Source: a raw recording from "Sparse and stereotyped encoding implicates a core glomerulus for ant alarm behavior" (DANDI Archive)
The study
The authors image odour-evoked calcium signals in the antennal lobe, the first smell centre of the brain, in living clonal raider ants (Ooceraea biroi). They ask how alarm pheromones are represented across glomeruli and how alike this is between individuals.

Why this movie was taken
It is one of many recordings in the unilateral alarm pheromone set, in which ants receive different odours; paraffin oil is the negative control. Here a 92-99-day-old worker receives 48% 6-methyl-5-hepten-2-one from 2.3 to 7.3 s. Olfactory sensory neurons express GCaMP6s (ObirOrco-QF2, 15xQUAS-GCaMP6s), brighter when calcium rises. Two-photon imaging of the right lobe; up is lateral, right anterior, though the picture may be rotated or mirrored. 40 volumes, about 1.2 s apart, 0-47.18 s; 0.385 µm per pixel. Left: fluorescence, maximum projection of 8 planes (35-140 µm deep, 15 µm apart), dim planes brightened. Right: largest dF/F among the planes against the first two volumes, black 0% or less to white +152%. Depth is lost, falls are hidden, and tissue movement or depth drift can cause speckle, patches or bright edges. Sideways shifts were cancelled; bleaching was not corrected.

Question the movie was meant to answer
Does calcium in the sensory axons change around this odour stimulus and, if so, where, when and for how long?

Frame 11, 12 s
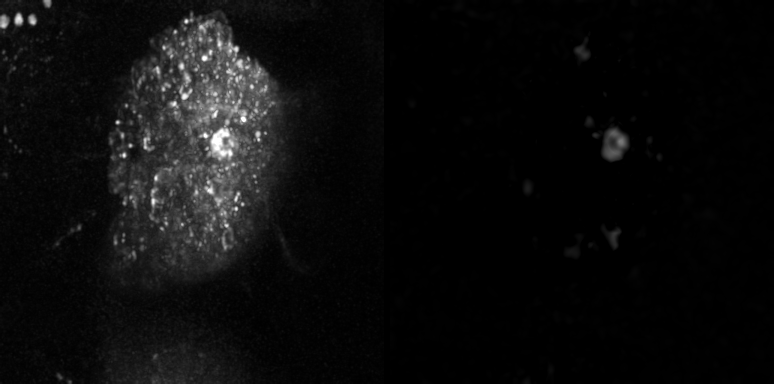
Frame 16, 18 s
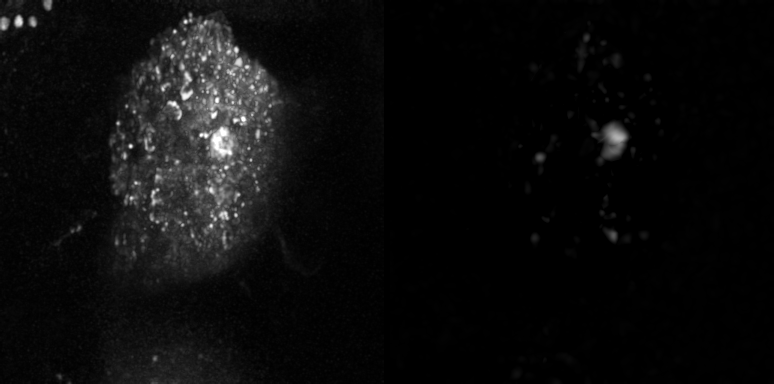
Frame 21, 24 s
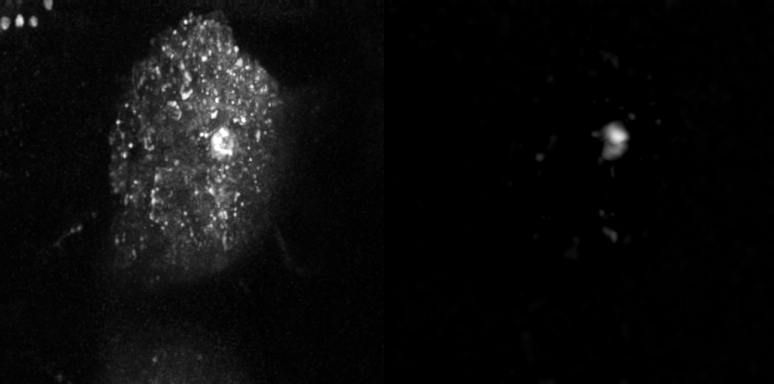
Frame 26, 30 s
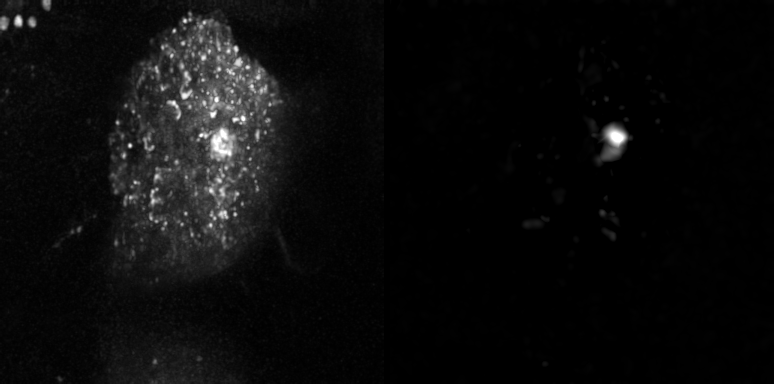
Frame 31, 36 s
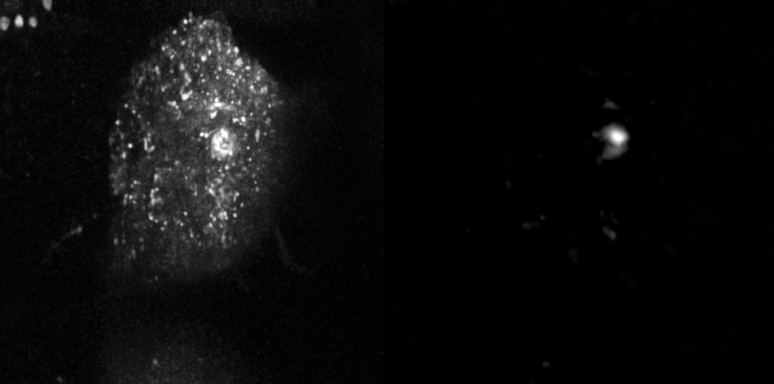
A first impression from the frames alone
Sensory terminals keep gaining calcium long after a 5 s puff and do not recover by the end. Frames: the cluster appears near 7 s, when the valve is closing. It climbs to the top of the dF/F scale by 27-28 s and is still high at 47 s. The raw signal agrees clearly at 12 s, but later raw gains are much smaller than the dF/F gains. Established knowledge: receptor neurons usually adapt to steady odour, and GCaMP6s decays within seconds. Inference: lingering ketone, afterdischarge, slow receptor unbinding, or unusually slow calcium removal in this receptor class. A persistent input would suit an alarm state that outlasts the pheromone pulse, but that is a guess. Persistence is secure; the late growth is partly confounded by drift.

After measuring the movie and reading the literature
One ant smell centre stays lit after odour
In 4 of 4 trials in three ants, a five-second puff of an alarm scent made one cluster of smell-nerve endings brighten slowly, for many seconds after the puff, and it was still bright 40 seconds later; whether the nerves themselves persist or the scent simply lingered was not tested.

The cause of this signal was not tested and cannot be here: no odour measurement at the antenna, no spikes, no reference label and no paraffin movie were available. What follows establishes the signal, not its mechanism.

A five-second puff of 6-methyl-5-hepten-2-one brightens one glomerulus-sized cluster of sensory axons, and it does not recover within 47 s. This holds in 4 of 4 ketone trials from three ants and in 0 of 2 trials with other odours. A scan of every disc in the lobe, made without choosing a place, picks the same cluster in all four ketone trials, at 1.67-2.12 times baseline relative to the lobe; the next best disc reaches 1.21-1.46, and no disc in the two other movies exceeds 1.42. The raw brightness stays above baseline even without correcting for fading. That it is one and the same glomerulus across ants is inferred from position.

The first reader's second claim, growth to 28 s, is too strong. In this movie the lobe-corrected signal rises until about 19-23 s, some 12-16 s after the valve closes, and is then nearly flat. The further dF/F climb is in the upper part of the cluster, while the dF/F of the lower rim falls and the early ring turns into an off-centre blob. Depth drift through a maximum projection would do this. The trials also differ: one in the same ant keeps rising, partly at a lobe-wide jump, and one in another ant slips a little.

Why it persists is open. A rise after closing needs continuing input, so slow calcium clearance alone is unlikely (inference). Lingering ketone from a 48% source is the simplest cause, about 50%. Against it, one weak site in the same trial came and went between 8 and 19 s, but it is a single case, visible only in dF/F, and a less sensitive receptor would fall silent first. Decaying sites under heptanol show that the indicator can recover, but heptanol was given at a quarter of the concentration. A response intrinsic to the receptor or neuron, about 30-35%, has a fly precedent in Or42b neurons that fire for minutes after a half-second pulse (PMC4735300). A trace carried into the next trial was examined and is ambiguous.

The source paper could not be opened. Its follow-up reuses time series from it, so these time courses are probably plotted there. The signal is solid; its meaning is unresolved, and its novelty is small. A photoionisation trace and a clean-air flush would decide.

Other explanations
1. Receptor- or neuron-intrinsic prolonged response (slow unbinding, afterdischarge), about 30-35%. For: the brief site in the same trial; two sites in the same ant under heptanol decay ((189,260) 1.71 at 9.7 s to 1.25 near 22 s; (261,146) 1.44 at 22 s to 1.0 at 47 s); fly precedent. Against: heptanol was given at 12%, is another molecule, and drives other sites, so it does not match the ketone; no odour or spike measurement.
2. Slow calcium clearance or GCaMP6s saturation alone, about 10%. For: flat plateau. Against: a tail alone cannot explain a further rise for about 12-16 s after closing.
3. Depth drift, bleaching or projection alone, under 5% for persistence. Against: 4 of 4 ketone trials, 0 of 2 others, top disc in a selection-free scan; same footprint in the two trials of this ant (change-map correlation 0.67 near the cluster, 0.15 away). For: smaller sites drift slowly in both odours ((220,216): 1.95 under heptanol, 1.48 here), and image correlation to baseline falls to 0.79. For the late dF/F growth of the main movie drift is the likeliest cause, about 75%.
4. Response to any puff: not seen at this place with heptanol in the same ant (0.63); paraffin oil untested.

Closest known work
PMC4735300 (passages opened), Boyle et al. 2016, the nearest: a 0.5 s pulse of methyl 2-propenoate leaves Drosophila ab1A (Or42b) neurons firing about 60 spikes/s above spontaneous for several minutes; receptor-specific, and other neurons driven by a prolonged activator recover, which argues against residual odour. Same: receptor neurons active long after a pulse of one odour. Different: spikes; strong immediate phase decaying to a tonic level, not a slow climb; a control for residual odour that is missing here. Left as new: only the ant, the ketone and the slow climb to a plateau, and the source paper may already plot these.
PMC5960692 (passages opened): Drosophila ORN axon calcium with on, off and prolonged responses, odour pulses checked by photoionisation detector; in most glomeruli positive responses reached baseline within 20 s.
PMC11265976 (results, methods, captions opened), same laboratory: 3-hexanone responses in PGb decline more slowly in old ants; this ketone was not in its panel; no detector trace in the passages read.
PMC9941220 (passages searched): alarm behaviour; no match for this ketone.

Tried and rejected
Bleaching: the lobe fades while the cluster rises, and the raw rise survives without correction in 4 of 4. Sideways motion: 0.4 px or less. Baseline choice: three choices agree. Choosing the place by eye: a blind scan finds the same cluster in 4 of 4. Projection: the left panel is a maximum over 8 planes with no temporal averaging or excerpting (40 of 40 volumes). It hides falls in dim planes and can change which plane dominates, so it could produce the shape change and late dF/F growth; it is unlikely to produce the plateau, since the same projection shows decaying sites under heptanol. Per-plane data were not available, so this was not tested directly. Display clipping: dF/F clipped from 27 s; left panel clipped in at most 15% of the disc, so it can flatten a plateau slightly. Void: hot-spot numbers in a check at (118,165), misplaced by 8-bit overflow, redone in a check. Automatic regions for other2 and other5 in a check followed motion and were replaced. The search for brief sites found one convincing case here; those in other movies mostly follow motion steps. Jumps in rec_16000317 (about 37 s) and rec_15993420 (about 39-40 s) are not read as kinetics. Searches ran out.

